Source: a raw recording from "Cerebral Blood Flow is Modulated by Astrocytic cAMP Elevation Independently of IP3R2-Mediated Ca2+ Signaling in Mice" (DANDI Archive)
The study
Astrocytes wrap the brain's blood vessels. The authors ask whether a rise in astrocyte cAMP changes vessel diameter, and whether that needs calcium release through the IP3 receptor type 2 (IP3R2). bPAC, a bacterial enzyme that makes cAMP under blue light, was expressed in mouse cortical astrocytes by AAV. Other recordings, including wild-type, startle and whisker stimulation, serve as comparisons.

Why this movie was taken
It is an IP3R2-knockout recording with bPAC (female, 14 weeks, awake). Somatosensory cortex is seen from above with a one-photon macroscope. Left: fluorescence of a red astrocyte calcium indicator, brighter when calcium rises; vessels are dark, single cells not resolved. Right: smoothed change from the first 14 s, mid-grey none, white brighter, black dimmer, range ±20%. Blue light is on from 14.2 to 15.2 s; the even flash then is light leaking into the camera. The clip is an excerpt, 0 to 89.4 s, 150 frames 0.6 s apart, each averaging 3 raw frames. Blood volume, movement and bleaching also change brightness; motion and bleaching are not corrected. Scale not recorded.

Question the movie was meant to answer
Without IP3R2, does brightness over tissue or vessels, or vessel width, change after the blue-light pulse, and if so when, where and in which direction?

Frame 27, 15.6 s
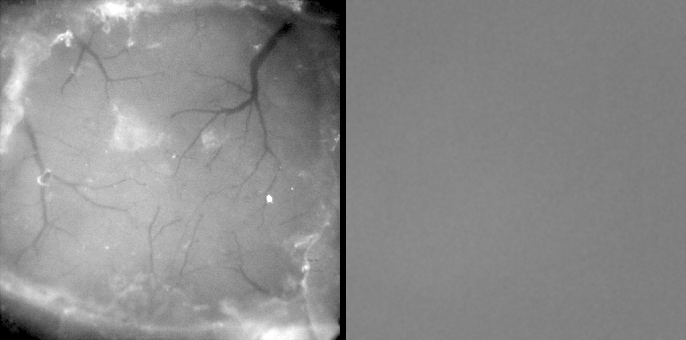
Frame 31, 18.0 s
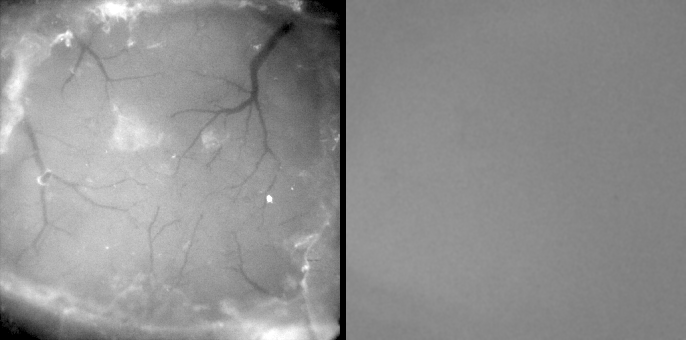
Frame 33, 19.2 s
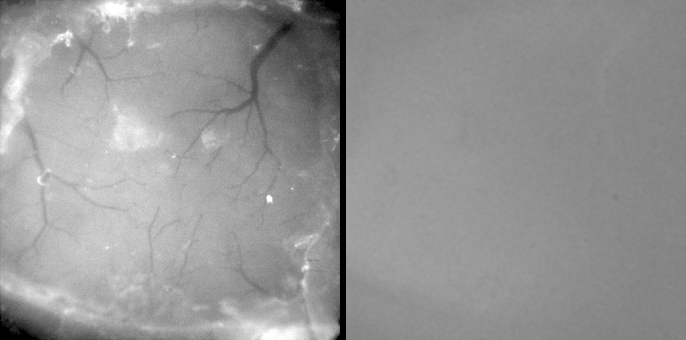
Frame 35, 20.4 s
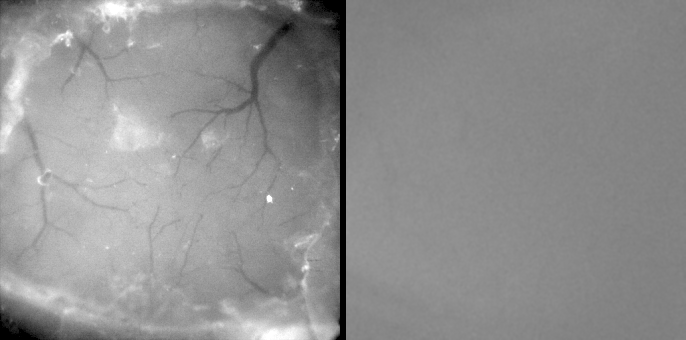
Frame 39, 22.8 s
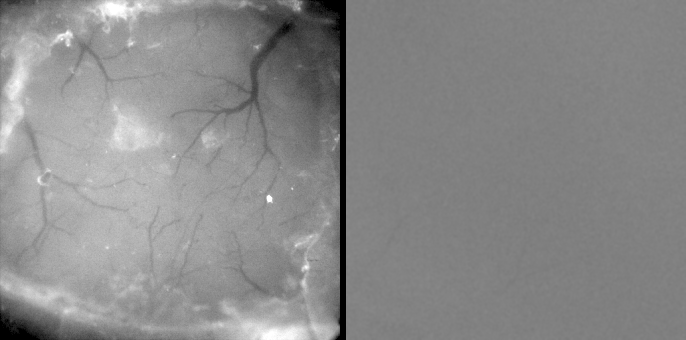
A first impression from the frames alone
A tissue brightening follows the bPAC pulse without IP3R2 and keeps growing for about 4 s after the light ends. Seen: with the leak gone at 15.6 s, the tissue climbs to 2.8% overall and 4.4% over the left and lower left at 19.2 s, then returns to baseline by about 23 s. No other positive excursion in the clip exceeds 0.9%. Known: IP3R2 is the main store-release route in astrocytes, and direct blue activation of R-GECO1 relaxes within about a second (PMC3586699), so it should fade rather than grow. The notes report a similar rise in the other bPAC recordings examined. Inference: cAMP could raise astrocyte calcium by entry or another store. Less absorbing blood in the microvessels would also brighten the tissue and is not excluded.

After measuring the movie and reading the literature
Cortex brightens after blue light, without IP3R2
In three of three mice lacking the main astrocyte calcium-release channel, a one-second blue pulse meant to activate a cAMP-making enzyme is followed by a brightening of the red astrocyte indicator that outlasts the light and grows for a few seconds, but with no enzyme-free control it cannot be called calcium or blamed on cAMP.

Two tests that the claim needs could not be run: the same pulse without bPAC, and with a red protein blind to calcium. What follows is therefore about a brightening, not yet about calcium.

The first reader's description is right. In this IP3R2 knockout, tissue stands 0.54% above baseline once the leak has gone, climbs to 2.71% at 19.2 s and is back by 22.8 s; lower-left cortex goes from 1.36% to 4.35%. Nothing else exceeds 0.9%. Measured in the unsmoothed left panel against the right side, the event averages 2.23%, where unstimulated windows reach 0.10%. The image does not move.

The brightening appears in 5 of 5 pulse recordings, from 3 of 3 knockout mice and one wild-type. Its growth after the light is firmer than noise in 3 of 5, one from each knockout mouse; it is marginal in this mouse's other recording and not significant in the wild-type. Lower-left peaks fall between 16.2 and 19.8 s, so the 4 s climb is not a rule. Nor is the return: two knockout recordings sink to about -2%, and the wild-type stays raised on the left.

Processing is an unlikely cause. Each frame averages 0.6 s, and frame 27 starts 0.4 s after the recorded light end, so leak should not be in it; smoothing affects only the right panel; only the flash is clipped. The excerpt shows one pulse per recording.

Is it calcium? Some red indicators are switched brighter by blue light. That could make the immediate step. Growth is harder to get that way, since R-GECO1 relaxes in about a second. In one mouse with similar leak, the step differed 3.9-fold and the peak 2.3-fold between recordings, while dye brightness can account for about 2-fold; this leans towards living tissue but is within reach of noise. Against it, step and growth share one map in the knockouts, as a single light effect would.

Less blood would also brighten tissue. Visible vessels do not narrow measurably, and vessel contrast predicts at most 0.5% where 3-6% is seen. Blue light in naive brain dilates arterioles, the wrong direction. Capillaries are unmeasured, and the calibration is poor in this movie.

The leading account, about 45%, is an indicator response to cAMP, probably calcium, without IP3R2. Nearest opened precedent: light drive of a Gs receptor raising calcium in cultured astrocytes through adenylate cyclase. A review says Gs receptors generally do not raise astrocyte calcium. The source paper could not be read and may already plot these traces.

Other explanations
1. Blue photoswitching of the indicator, whole signal: about 20%; about 50% that it contributes to the step. For: step in 5 of 5 movies (lower left 1.3-6.5%); RCaMP3 and jRGECO1a switch under blue, RCaMP3 persistently; early and growth maps alike in knockouts. Against: growth beyond null in 3 of 5; step size varies in one mouse.
2. Less absorbing blood: about 18%. For: brightens tissue; vessel contrast deepened by 0.54 in rec_16130106. Against: vessel contrast, scaled by its relation to tissue in spontaneous fluctuations, predicts -1.1 to +0.5% on the left against 3.0-6.4% seen, wrong sign in 3 of 5; blue light dilates naive arterioles, which should darken. Weakness: that relation is r = 0.1 in this movie, and capillaries are not seen.
3. pH, metabolic or optical change at the dye: about 10%, not tested.
4. Startle to the flash: about 5%. Against: fixed one-sided location in all mice; quiet startle session.
5. Residual leak, motion, bleaching, display: about 2%. Against: pulse recorded as ending 0.4 s before frame 27; no drift; leak falls about 1.3-fold across the field while response falls about 4.5-fold.

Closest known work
Nearest opened: PMC4169180 (passages read). Light on optoβ2AR (Gs) raised calcium in cultured astrocytes, abolished by an adenylate cyclase inhibitor and by a PLC blocker, largely via ATP. Same: light drive of the cAMP pathway raises astrocyte calcium. Left as new: awake cortex, a direct cyclase, and IP3R2 absent, only if the signal is calcium.
PMC12260423 (source; tried, not readable): same data, may contain the result.
PMC3586699 (passages): R-GECO1 photoactivation, the main artefact; RCaMP does not switch.
PMC13167472 (passages): jRGECO1a and RCaMP3 photoswitching.
PMC5290324 (passages): blue light dilates naive arterioles without astrocyte calcium.
PMC12554215 (passages): photoactivated cyclase in cortical astrocytes; LTP independent of IP3R2, haemodynamic increases; different read-out.
PMC6981284 (passages): in vivo astrocyte calcium blocked by α1, not β, antagonist.
PMC10083367 (passages): Gs generally reported not to raise astrocyte calcium.
PMC10487464 (passages): blue LED on macroscope, Gq receptor, vessels.
PMC8533159 (abstract only): calcium entry in astrocytes.

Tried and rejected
Leak geometry as the whole explanation: leak and response maps differ, but leak may not report blue dose, so dose geometry stays possible.
Vessel constriction as driver: contrast, width and regression do not predict the rise; no proven sensitivity to capillaries.
Separating step from growth by location: failed, maps correlate 0.73-0.82 in knockouts (0.20 in wild-type).
Growth in all five movies: rejected, 3 of 5 clear. An earlier draft claimed five of five.
Return to baseline as general: not so. rec_16130106 and rec_16130086 then fall to about -2% or lower; the wild-type lower left stays at +1.9% over frames 40-60.
Wild-type versus knockout: one wild-type of different age; no conclusion.

